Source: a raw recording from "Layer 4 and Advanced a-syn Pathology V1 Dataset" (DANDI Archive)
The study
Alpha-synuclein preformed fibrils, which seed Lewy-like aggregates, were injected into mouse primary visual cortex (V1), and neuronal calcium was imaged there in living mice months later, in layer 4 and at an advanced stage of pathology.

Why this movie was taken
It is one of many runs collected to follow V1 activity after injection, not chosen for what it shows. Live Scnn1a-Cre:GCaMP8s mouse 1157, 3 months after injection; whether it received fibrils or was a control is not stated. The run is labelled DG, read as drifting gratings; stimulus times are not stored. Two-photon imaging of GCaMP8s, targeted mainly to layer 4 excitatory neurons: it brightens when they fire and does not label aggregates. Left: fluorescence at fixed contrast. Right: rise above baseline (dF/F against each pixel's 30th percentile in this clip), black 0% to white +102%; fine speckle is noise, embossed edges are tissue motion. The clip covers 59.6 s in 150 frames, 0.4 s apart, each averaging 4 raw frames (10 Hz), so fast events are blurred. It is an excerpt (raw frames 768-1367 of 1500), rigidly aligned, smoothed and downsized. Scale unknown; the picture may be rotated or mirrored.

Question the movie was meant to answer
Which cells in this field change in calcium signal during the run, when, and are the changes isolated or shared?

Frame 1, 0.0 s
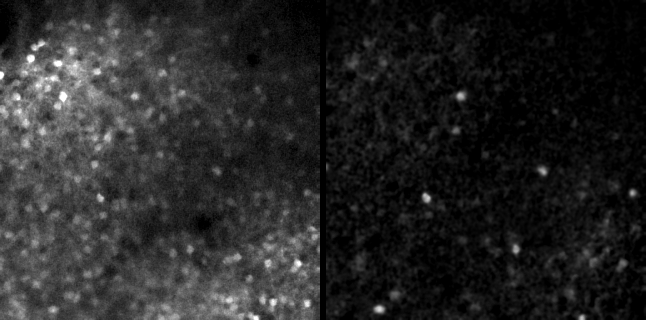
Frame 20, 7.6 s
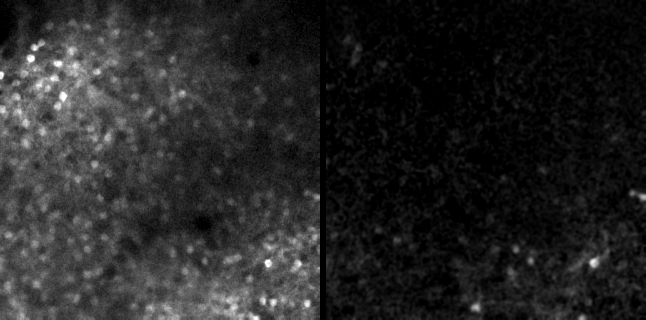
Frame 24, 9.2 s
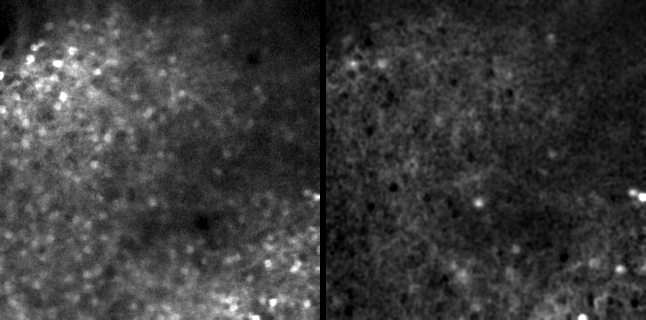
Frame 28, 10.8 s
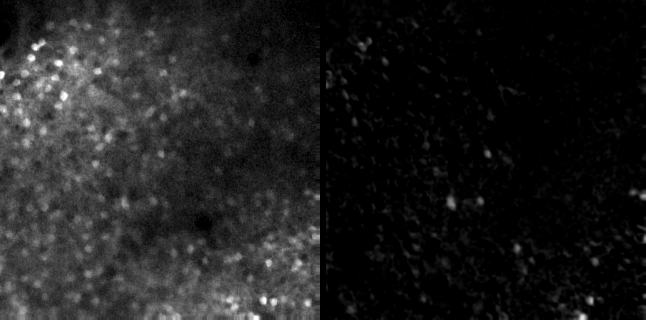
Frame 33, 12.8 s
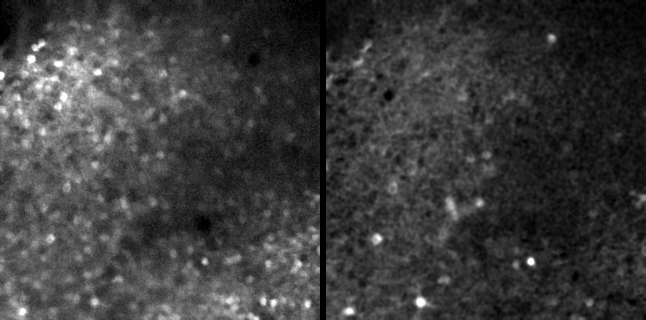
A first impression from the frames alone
A faint 4 s clock lies under much larger shared activity that does not keep to it. According to the earlier analysis, about a tenth of the neuropil variance repeats every 4.0 s, aligned with run start, in this and other runs of the dataset. The large shared rises listed in the notes (4.8, 6.8, 9.2, 12.8-15.6, 19.6, 26.4, 31.2, 34.4, 40.8, 43.2, 45.6, 50.4, 58.8 s) fall at widely different phases of a 4 s cycle. If the clock is a grating cycle, most of the common drive to these layer 4-targeted neurons is not simply stimulus-locked and probably reflects internal state, arousal or movement. A low ratio of evoked to ongoing signal would be a useful quantity to compare between fibril-injected and control mice.

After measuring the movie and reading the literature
Weak 4-second rhythm beneath larger shared cortical activity
In six of six recordings from mouse visual cortex a 4-second rhythm sits under larger field-wide brightness changes that a fixed cycle does not explain, but whether the larger part is internal brain activity, varied visual responses or tissue motion cannot be told from these movies.

Three tests the idea needs cannot be run: stimulus times, a blank-screen run, and running or pupil records are all missing. A fourth came out against it. When I injected visual responses that differ in size and timing by random direction, and made them 60% of the variance, the fixed 4 s share was as low as the observed 11% in 34-56% of simulations. A small locked share therefore does not show that most drive is internal.

What is seen is narrower. A 4.0 s rhythm is present in 6 of 6 movies taken together, with similar phase from run start, well beyond 2,000 surrogate sets. In 5 of 6 it is significant alone; the main movie is the exception (p 0.09), though the other runs predict its phase (p 0.013). 'About a tenth' fits the main movie; the others range from 15 to 34%. In all 6 the part outside a fixed cycle has the larger variance, about eightfold here and two- to sixfold elsewhere.

The larger rises are not fully free of the clock. The 9 main peaks above 1 sd show no preference (R 0.07). The 12 steepest onsets do (p 0.022), but not the top 8 or top 20; pooled over six runs, onsets lock at every choice tried. Nine of the reader's 13 times fall in the half-cycle predicted bright, which settles nothing.

The clock appears to lie in tissue in the main movie: a vessel with 44% of its surroundings' brightness has 4% of their locked signal. Elsewhere vessels alone do not exclude a gain change; vessel and soma together exclude a pure one in 5 of 6 runs. Aliasing of a faster rhythm by frame averaging is unlikely but not excluded.

Motion is a stronger rival than the reader allowed. All 9 main peaks lie within one frame of a moved or degraded image, against 55% of frames, and such measures share 43% of the variance. They could mark arousal, artefact or both; displacement alone hardly correlates (-0.10).

I put ongoing or state activity first at about 50%, varied grating responses at 25%, motion or focus at 20%. Ongoing activity larger than visual responses is known in mouse cortex (PMC6510533), and V1 neuropil carries both kinds of signal (PMC5519560). What is left as new is that these six movies carry a recoverable 4 s clock. The proposed disease measure is untested: no treatment is stored, and the ratio differs nearly threefold among runs of one mouse.

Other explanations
1. Grating responses that vary with direction, timing or gain: about 25% as main source of the unlocked part. For: onset preference (main p 0.022, sensitive to how many onsets are taken); 28% of variance between whole-cycle means; injection test above. Against: one response shape with varying gain only is unlikely; injected at 60% it always exceeded the 0.319 surrogate limit, while the data give 0.265. In other2, other4 and other6 a varying gain does exceed the surrogates' 95th percentile. No repeat across runs; random order not excluded.
2. Brain motion or focus change: about 20%. For: 9 of 9 peaks near moved or degraded frames (55% expected), 43% shared variance, blur at frames 86 and 103. Motion may also accompany arousal. Against: locked share little changed after regressors (0.111 to 0.095), and 0.167 on still frames (108, not bias-corrected); image detail rises with neuropil.
3. Equipment rhythm, light leak or gain as the clock: about 10%. Against: main vessel 4%; a pure gain with any dark level is excluded by vessel versus soma slopes in 5 of 6 runs. For: not excluded in other4; vessel locked fractions elsewhere (27, 32, 34, 44, 40%) are close to the lumens' own brightness fractions (21, 36, 50, 44, 53%), so vessels alone do not exclude gain there.
4. Synuclein pathology: not testable, injection status is not stored.

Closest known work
Nearest: PMC6510533 (opened, passages). Widefield imaging in mice; ongoing bilateral fluctuations were typically larger than visual responses and dominate trial-to-trial variation. Same: modest response under larger shared activity. Differs: widefield, detection task, known stimulus times, both hemispheres.
PMC5519560 (opened, passages): two-photon neuropil in layer 2/3 of V1; grating-driven, with stimulus-independent modulation coherent over at least 200 um and dependent on brain state. Differs: layer, known stimuli.
PMC8643497 (opened, passages): fibril-seeded mice, somatosensory layer 2/3; more spontaneous activity, stronger whisking responses. Differs: area, layer, treatment known.
PMC7728401 (not opened; abstract seen): model separating evoked from spontaneous calcium activity, including mouse visual cortex.
Left as new: only that a 4 s clock, in phase from run start, can be recovered from these six layer 4-targeted movies without stimulus times.

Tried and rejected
Eight-second period: joint amplitude 0.042, equal to the median over periods. Repeating sequence within the run: no convincing repeat; similarity of population patterns rises at 10-12 cycles in several movies, but few pairs remain and detrending may contribute. Locked somata after neuropil regression: 2.8% of 357 cells in main, within the null maximum of 3.4%, so no cell-specific clock shown there. It exceeds null maxima in 5 of 5 others: 13.9, 5.6, 3.0, 18.4, 4.1% against 5.5, 4.1, 2.3, 2.6, 2.6%. With only 0.7 neuropil subtraction 14.6% of main cells look locked, largely shared signal. Regressing the blur measure halves main locking (0.111 to 0.054), and lowers it in other2 from 0.34 to 0.10; I did not use it as a correction because that measure rises with brightness itself. Locking is uneven in the main clip: 0.13, 0.49, 0.12 by 20 s thirds, five cycles each.
Processing: 10 output frames fit one cycle exactly, so folding is not smeared, but averaging 4 raw frames could alias a 2.25 or 2.75 Hz rhythm to 4 s at about a tenth of its amplitude; raw frames would be needed to exclude this. The left panel was converted back from the 8-bit display using an estimated dark level. The clip is 60 of 150 s, which limits all statistics to 15 cycles. The 30th-percentile panel was not used.

